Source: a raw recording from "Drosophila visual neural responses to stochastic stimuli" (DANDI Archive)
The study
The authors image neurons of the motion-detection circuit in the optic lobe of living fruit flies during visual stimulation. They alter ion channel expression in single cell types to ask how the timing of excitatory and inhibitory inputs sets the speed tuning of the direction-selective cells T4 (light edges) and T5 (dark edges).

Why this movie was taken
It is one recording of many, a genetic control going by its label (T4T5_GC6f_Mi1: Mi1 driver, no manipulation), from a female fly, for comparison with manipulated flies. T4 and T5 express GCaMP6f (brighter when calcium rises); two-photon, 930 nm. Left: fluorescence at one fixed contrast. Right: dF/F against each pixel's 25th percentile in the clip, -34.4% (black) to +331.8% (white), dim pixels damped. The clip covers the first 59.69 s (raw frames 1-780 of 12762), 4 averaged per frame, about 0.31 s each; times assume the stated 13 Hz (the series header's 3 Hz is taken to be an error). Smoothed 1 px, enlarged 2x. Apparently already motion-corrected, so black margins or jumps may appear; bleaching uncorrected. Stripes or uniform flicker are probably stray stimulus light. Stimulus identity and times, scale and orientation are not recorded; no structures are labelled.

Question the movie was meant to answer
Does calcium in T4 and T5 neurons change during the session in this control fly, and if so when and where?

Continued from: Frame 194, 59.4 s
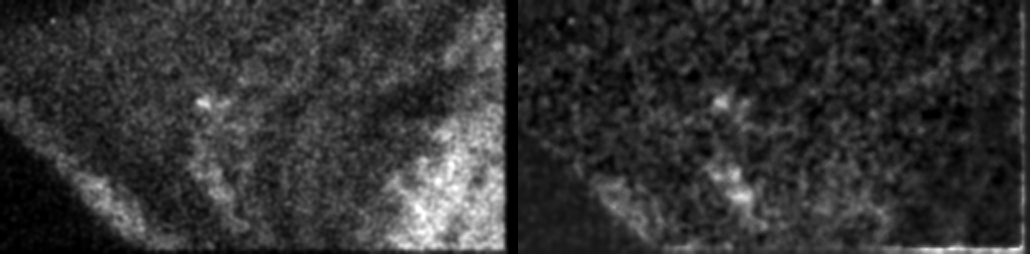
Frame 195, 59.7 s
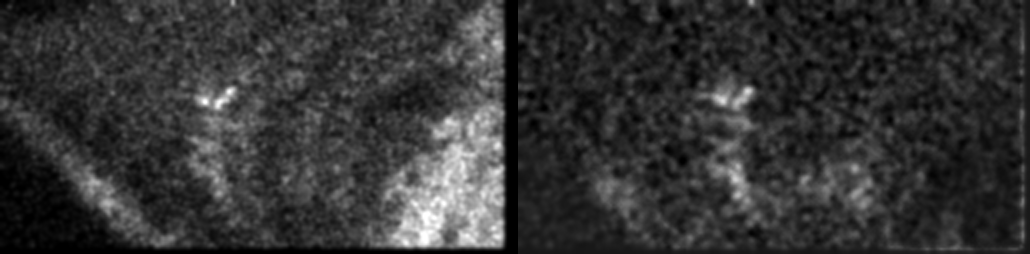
T4/T5 activity is shifting along the presumed lobula plate layer, and a second terminal zone is active beside it. The boutons farthest from the neuropil's lower edge brighten and spread into a small forked cluster, weak signal partly fills the gap, and the first group breaks into dimmer spots. Raw fluorescence changes the same way, so drive is probably passing to neighbouring columns, as in the first episode. The zone toward the cell-body mass now forms a patchy group, in the place of the first episode's second strip, which strengthens the idea of a second layer responding alongside. The image margin shifts, but displacement alone would not readily give opposite changes along one layer.

The presumed dendrites in the band weaken while terminals stay active, so their pairing remains unresolved.

In this control fly, then, T4/T5 calcium rises most strongly in brief, local, often travelling episodes, each while stray light is increasing. Visual drive by moving bright edges is the likeliest cause, although the pattern on the screen is not recorded. Weaker signals accompany the fall of the light, and this third response is cut off before it decays.

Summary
T4 and T5 compare differently timed excitation and inhibition in their dendrites. From other work, preferred-direction motion depolarises them and raises calcium in axons sorted into four lobula plate layers; T4 prefers bright edges and T5 dark ones (PMC5582866). Here GCaMP6f reports that calcium in presumed terminals and a presumed dendritic band.

The cells mostly rested, with three clear episodes. From 9.8 to 13.2 s, one end of the band brightened, then terminals activated in sequence along two presumed layers, peaking near 12 s. From 33.8 to 36.6 s, a curved strip between those two lit almost at once, then the band peaked as terminals faded. From 58.2-58.5 s to the clip's end, the band led again and terminals followed at the first episode's sites. Each completed episode decayed within about a second, without rebound. Weak signals appeared near 23-26.5 and 46-48 s, and paired upper sites pulsed three times between 53 and 57 s.

An even stray light, seen also where there is no tissue, rises from about 9, 33 and 57.5 s, holds for several seconds and falls at 21-26 and 45.5-49.5 s. It lifts dF/F everywhere by about 20-25% without any calcium change, and marks the stimulus: strong responses occur while the screen apparently brightens.

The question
Yes: calcium changes in brief local episodes near 9.8-13.2, 33.8-36.6 and 58.2-59.7 s. The frame at 12.0 s shows strong terminal groups in two strips, 59.7 s terminals and band together, 36.6 s the band's residual signal, and 0.0 s rest. Raw fluorescence rises in the same places, so displacement alone is unlikely. Four other control flies show similar light cycles at nearly the same clip times, and their main responses also fall around the rises, so visual drive is well supported. The answer for the session is partial: the clip covers 780 of 12762 raw frames and cuts off the third episode. It cannot show pattern, speed tuning, cell type or any difference from manipulated flies.

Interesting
First, the first and third episodes share sites and order, band then terminals from the lower edge; the second uses a different strip and ends in the band. Bright edges moving in different directions, each driving its own subtypes, would explain both. Confidence is moderate for the switch of layer, low for direction. Stimulus logs and layer markers would test it.

Second, strong activity accompanies brightening, and only weak activity darkening. T4 may dominate this plane, with T5 weakly driven or out of focus; if so, the band is probably medulla layer 10. In two other control flies clear responses also accompany the darkening, so this is no general property. Confidence is low to moderate. T4- or T5-specific drivers would test it.

Third, two upper sites, in line with the two strips, pulse about every 1.8 s at 53-57 s with the light unchanged. Small moving features, eye or body movement, or internal activity could drive them; displacement is less likely. Behaviour tracking and blank-screen recordings would distinguish these.

